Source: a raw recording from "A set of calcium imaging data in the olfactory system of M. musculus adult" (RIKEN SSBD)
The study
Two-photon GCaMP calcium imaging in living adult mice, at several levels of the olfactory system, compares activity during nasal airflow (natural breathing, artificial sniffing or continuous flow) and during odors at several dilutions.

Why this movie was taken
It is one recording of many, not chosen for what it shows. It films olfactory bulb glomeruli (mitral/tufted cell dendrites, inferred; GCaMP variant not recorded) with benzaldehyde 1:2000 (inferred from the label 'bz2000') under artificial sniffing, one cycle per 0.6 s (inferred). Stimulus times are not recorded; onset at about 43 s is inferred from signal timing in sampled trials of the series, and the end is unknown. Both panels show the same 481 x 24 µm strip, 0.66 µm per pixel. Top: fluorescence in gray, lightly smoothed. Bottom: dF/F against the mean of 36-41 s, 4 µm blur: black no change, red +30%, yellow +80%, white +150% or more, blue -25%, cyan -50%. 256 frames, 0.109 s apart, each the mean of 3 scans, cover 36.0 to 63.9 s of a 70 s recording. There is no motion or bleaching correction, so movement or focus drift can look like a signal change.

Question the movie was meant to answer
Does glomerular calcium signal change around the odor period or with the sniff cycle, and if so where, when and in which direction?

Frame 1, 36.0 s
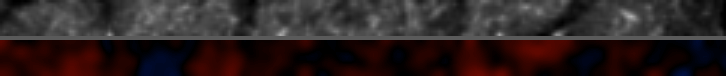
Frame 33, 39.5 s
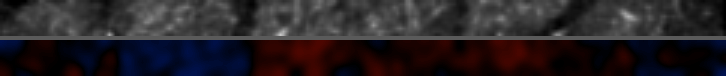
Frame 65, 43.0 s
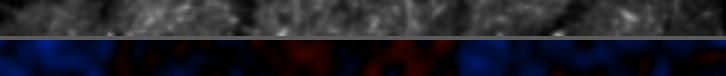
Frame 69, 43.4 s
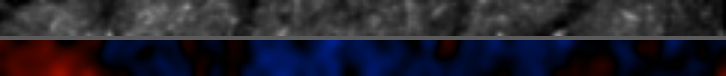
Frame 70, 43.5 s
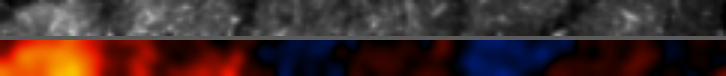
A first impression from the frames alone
Sniff phase of the first glomerulus advances during odor and advances further afterward. Notes: it lags the near territory by about 0.12 s before odor, peaks with it during odor, and leads it by 0.1-0.15 s at 57-61 s. The phase therefore does not return when most of the calcium response ends. The reference territory barely responds to odor, so it may serve as an internal sniff clock. Inference: latency could be set by receptor drive, local inhibition or a lasting change in excitability. The shift is close to the 0.109 s frame interval, and pulse shape and slow dye can bias it.

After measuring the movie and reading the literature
Smell leaves one glomerulus out of sniff step
In one odor trial in one mouse, the calcium pulse that a smell-processing unit makes with each artificial sniff moved from about 0.13 s after that of a weakly responding neighbor to nearly in step during the odor, and was about 0.14 s before it (almost the reverse of the starting rhythm) for at least 4 s after most of the odor response ended.

This rests on one odor trial. No odor repeat, pump trace or manipulation is available, so repeatability and cause are untested.

Artificial sniffing drives a 1.67 Hz calcium rhythm in this strip of olfactory bulb. The first reader said that the leftmost glomerulus changes its place in the sniff cycle during odor and moves further afterward. The pixels bear this out. Relative to the territory past the wide cleft it lags by 0.126 s before odor, leads by 0.017 s during odor and by 0.139 s at 57-61 s. All 12 cycles before odor lag and all 7 at 57-61 s lead. The reference's own peak stays within about 0.01 s on a fixed clock, though it responds briefly to odor and its sniff amplitude halves. The glomerulus shifts as a block. Detrending, image drift, dye kinetics and averaging three scans do not give a shift of this size. The excerpt ends before recovery could be seen.

The comparisons are mostly favorable. With airflow alone the same glomerulus ends within 7 degrees of its starting phase, against 164 with odor. Yet it takes a small step in the same direction, 30 degrees, when the airflow period ends. In the odor trial the lasting change appears in 2 of 6 usable regions: this glomerulus and, weakly, a strip at x 200-240. Four of 6 have their original phase afterward, including one that moved later during odor. So the after-effect is neither general nor unique.

Two parts of the reading need correcting. The glomerulus is not back to rest: it rebounds to 1.8 times baseline and then falls below half. And 'advances further' is one description only. The total change, 159 degrees (139 to 179), is close to half a cycle, so the sniff may now suppress what it used to excite. The after-odor rhythm equals roughly minus 1.3 times the before-odor rhythm plus a small odor part. The waveform is too sinusoidal to decide. The lead also shrinks toward 62 s as the rhythm fades.

Earlier firing during excitatory odor responses is known in mitral cells (PMC7378796), and slow post-odor activity anticorrelated with the odor response is known in glomeruli (PMC13066794). What would be new is the lasting post-odor phase change, which I found in no passage read. The likely source, Iwata et al. 2017, could not be opened, so it may already show this.

The decisive test is repeated odor trials with the pump signal and unaveraged scans, following phase and sign from offset to recovery.

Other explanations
1. Measurement artefact (clock, detrending, drift, excerpting): about 3%. Fixed phase on the measured envelope returns 0.068, 0.073, 0.073 s. Averaging 3 scans returns simulated lags within 0.003 s in all windows.
2. Dye kinetics or saturation: about 5%. A first-order dye can delay this rhythm by less than 0.15 s; 0.1 to 0.8 s time constant changes lag by 0.06 s, against 0.265 s.
3. Unchanged air component plus residual odor: about 9%. Best sum needs -1.29 of the air phasor and +0.11 of the odor phasor, so an unchanged air part fails. An odor part that itself changes timing is not excluded.
4. Signal from neighbor g2, whose phase g1 matches after odor: about 6%. g1's modulation is twice g2's in raw units, 0.023 versus 0.011, and drops at the border. Shared input is possible.
5. Changed pump or airflow waveform after offset: about 7%; unrecorded. Ref, g2, g4 and g5 keep their starting phase, but g1 also steps by -30 deg after the airflow period, so some airflow dependence of g1 is real.

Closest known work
Nearest opened: PMC7378796. Putative mitral cells fire earlier in the sniff during excitatory odor responses (206.7 versus 268.6 ms after inhalation); tufted cells do not. Same sign as g1 during odor; the passages read do not test phase after odor. What is left as new is only the persistence and further shift after odor.
PMC13066794 (opened, passages): glomerular mitral/tufted calcium after odor is persistent and anticorrelated with the odor response, in awake mice. Also a lasting post-odor state, but of slow population patterns; passages read do not measure sniff phase.
PMC4672005 (opened, passages): mitral/tufted response timing changes with concentration and adaptation; passages read do not cover post-odor phase.
Patterson 2013 PNAS (odor afterimage): seen only as a citation, not opened. PMC5179112, PMC5719977, PMC3610170: search abstracts only.

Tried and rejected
Against the reading: (a) persistence is not unique to g1, since the strip at x 200-240 also stays shifted; (b) g1 shows a small same-direction step after airflow alone (-30 deg); (c) the lead shrinks toward 62 s as amplitude collapses; (d) g1 after odor matches g2's phase; (e) 4 of 6 usable regions show no lasting change. g6 and g7 are too incoherent after odor (0.51, 0.29) to count.
Rejected causes: frame interval (cycle-bootstrap ranges span at most about 0.05 s), slow envelope, detrending order, strip halves, dye lag, drift, repeated frames, three-scan averaging, clock drift. Second-harmonic shape could not separate advance from inversion. Earlier claims withdrawn: 'persistence is specific to g1', '6 s', and g4 simply moving 'later' in the odor.

